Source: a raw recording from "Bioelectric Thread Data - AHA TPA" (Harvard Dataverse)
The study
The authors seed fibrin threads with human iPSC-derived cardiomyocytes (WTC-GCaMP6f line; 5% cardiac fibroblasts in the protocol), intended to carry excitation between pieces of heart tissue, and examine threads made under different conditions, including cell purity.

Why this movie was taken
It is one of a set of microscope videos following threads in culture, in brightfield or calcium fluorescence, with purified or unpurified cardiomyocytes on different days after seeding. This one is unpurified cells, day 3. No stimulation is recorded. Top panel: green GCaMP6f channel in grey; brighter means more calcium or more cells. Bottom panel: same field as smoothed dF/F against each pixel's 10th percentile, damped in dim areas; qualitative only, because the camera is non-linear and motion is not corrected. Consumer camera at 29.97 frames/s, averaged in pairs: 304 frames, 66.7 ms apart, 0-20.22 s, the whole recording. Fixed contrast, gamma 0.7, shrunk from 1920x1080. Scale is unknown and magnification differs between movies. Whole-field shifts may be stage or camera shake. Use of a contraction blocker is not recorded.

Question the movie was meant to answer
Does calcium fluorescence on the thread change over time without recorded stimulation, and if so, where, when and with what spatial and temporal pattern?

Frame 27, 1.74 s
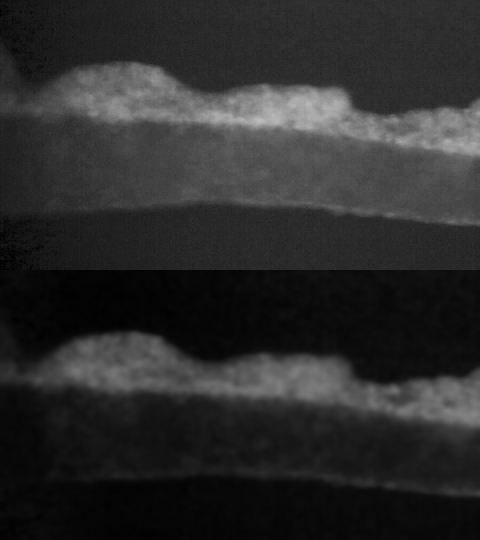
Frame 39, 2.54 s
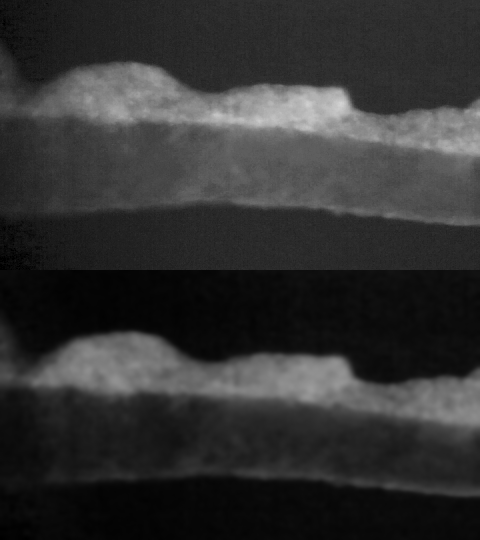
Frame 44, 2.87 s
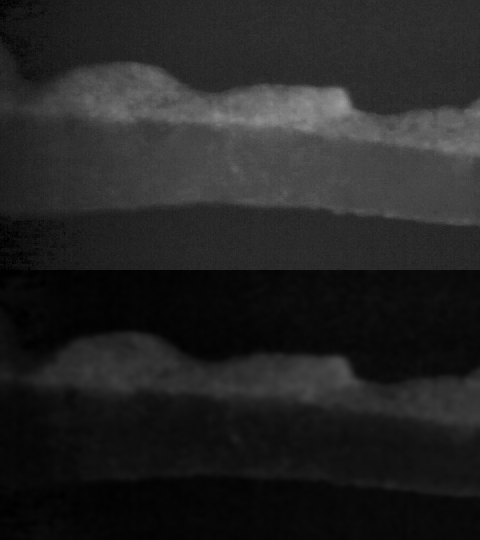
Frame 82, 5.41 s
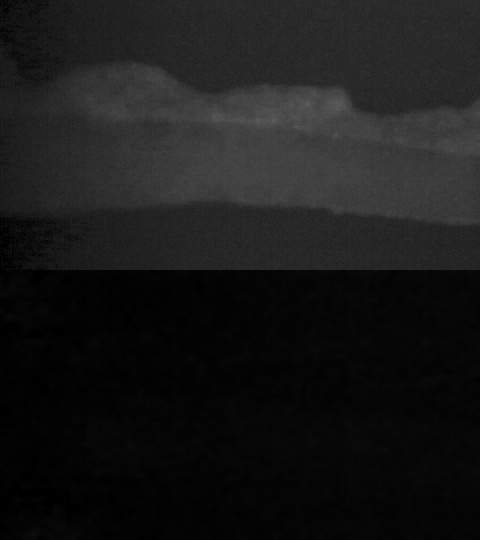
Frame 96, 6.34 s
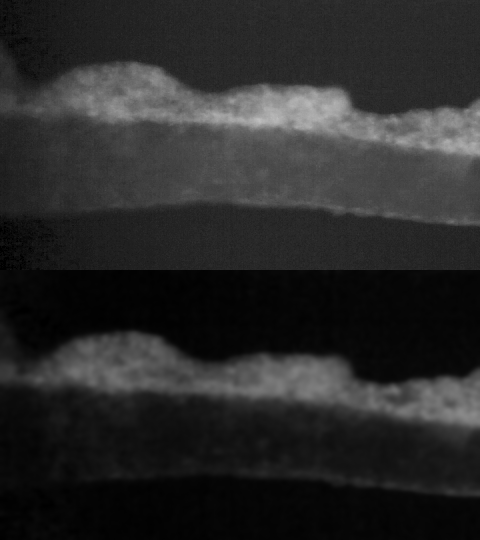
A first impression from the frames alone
The leading end of the strip seems to switch between beats while the interval barely changes. Seen: by interpolated rise times (notes), the far mound leads in beats 1, 2 and 5 by about 15-30 ms and trails by about 20 ms in beats 3 and 4. On the sheets the far mound looks relatively strong at 1.67 s, and relatively weak at 10.81 and 15.28 s. Established: coupled pacemaker tissue can shift its leading site, and a fixed camera delay cannot reverse sign. Inference: at least two groups of pacemaking cells, in or just outside the field, may have nearly equal periods and reset each other, so the thread has no dominant pacemaker. Caveat: the lags are well below the 66.7 ms sampling step. If the upstrokes of two mounds differ in shape, interpolation could change the apparent order with the sampling phase, so the summary's 'high' confidence should be lowered.

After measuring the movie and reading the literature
Heartbeat wave on a cell thread changes direction
In one 20-second film of a thread of human heart cells beating without recorded stimulation, the calcium rise came earlier on the right in three of five beats and earlier on the left in the other two, probably because more than one group of cells can start the beat.

Two limits come first. The unaveraged file of this movie was not available, and no cut, pacing, voltage or whole-thread recording exists, so the cause of what follows is untested.

Heart-muscle cells grown from stem cells can beat by themselves. In a coupled strand the earliest cells drive the rest, so the order of the calcium rise shows where each beat came from. The first reader suspected that the leading end of this strip changes between beats, but the lags were shorter than a frame.

The change is real in this thread. The right end leads the left mound by 18-28 ms in three of five beats (1, 2, 5) and trails by 18 ms in two (3, 4), at every level of the upstroke from 10 to 70%. In small blocks, beat 3 minus beat 1 is a smooth gradient worth 41 ms end to end, while beat 4 minus beat 3 is zero and beat 5 minus beat 1 is 4 ms. One fixed waveform resampled at every phase never changes sign. Averaging pairs in an unaveraged sister movie moved lags by about 5 ms at most. On the falling phase the shift goes the same way but the sign does not change. The interval shortens from 4.60 to 4.35 s.

Beat 2, the last before the left takes over, looks mixed: flat inside the left mound as in left-led beats, right-led elsewhere. This could be a fusion beat, with both sides firing. But it is one beat, the difference fades at the foot of the upstroke and in an early fit window, and the left-mound decay is uninformative. A change in upstroke shape or local delay explains it as well.

The best explanation is two or more sites able to start the beat. One hidden focus with two changing routes remains possible. Mutual resetting and the lack of a dominant pacemaker are not shown.

Neither of the two other movies with more than one beat reverses, although lags drift at one edge in one of them; two more have a single beat. So this is one thread.

The record does not mention it and no source paper was found. In stem-cell-derived cardiomyocyte monolayers, pacemaker sites are known to jump, including through a beat with two early sites (PMC8920264). What is left as new is the setting, a seeded fibrin thread. It matters modestly, because the thread is meant to conduct excitation rather than start it. A whole-thread recording of minutes, with a cut between mounds, would decide.

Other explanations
1) Sampling-phase, interpolation or pair-averaging artefact: phase cannot reverse the sign, and averaging moved day-5 lags by up to about 5 ms against a 41 ms effect. About 1%.
2) Camera, compression or brightness nonlinearity: smooth over 939 blocks and repeatable; for the lag profiles, pixel halves and other encodings agree. About 3%.
3) Motion: whole-field shift of about 0.4 px at onset, similar in all 5 beats. About 2%.
4) One pacemaker out of view or on the hidden side, reaching the strip by two routes whose relative delay changes. Not excluded, and could also give a mixed beat. About 20%.
5) Circulating wave changing direction: unlikely with quiet gaps between beats 4.3-4.6 s apart. About 3%.
6) For beat 2 only: an ordinary right-led beat with altered upstroke shape or local delay in the left mound. About 55%.

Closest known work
Nearest: PMC8920264 (opened). Stem-cell-derived cardiomyocyte monolayers on electrode arrays; the pacemaker region moved at least twice in 21 of 30 recordings, and its Fig 3 text describes a beat with two opposite corners early at once before the lead settles at the other corner. Same: leader switch between beats, lag scale (0-35 ms), a transitional two-site beat. Differs: flat culture and field potentials. Left as new: the switch on a 3D fibrin thread, by calcium, in 1 thread.
PMC4452796 (opened): neonatal rat monolayers, calcium mapping, 1.3-2.8 activation sites on average in 30 s. Differs in species and geometry.
PMC9135279 (opened): software that detects such translocations.
PMC6004416 (opened): human stem-cell cardiomyocytes on fibrin microthreads, conduction velocity from calcium; the passages read do not report direction changes.
PMC10528042 (opened): iPSC-cardiomyocyte fibrin fibres; passages read concern rate and synchrony.
PMC10932571 (opened): no match to the words searched.
PMC12900431 (not opened; abstract): phase resetting in hiPSC-cardiomyocyte spheroids.

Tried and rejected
Artefact tests that left the reversal standing: sampling phase, pair averaging on an unaveraged sister movie, duplicate frames (smallest differences all in frames 1-10), image shift.
Tests of the beat-2 pattern that it passed: checkerboard halves, gamma-encoded and squared brightness, doubled diastolic noise and phase resampling, crossings at 20-70% and two of three fit windows. Tests that weaken it: 10% crossing and the early fit window within the mound.
Falling phase: right-minus-left half-decay is +6, +16, +37, +36 ms in beats 1-4, a shift in the same direction but without a change of sign. Left-mound decay slopes differ between beats 3 and 4 by 11-39 ms per 100 px, so they decide nothing.
No conduction speed is given: scale unknown.

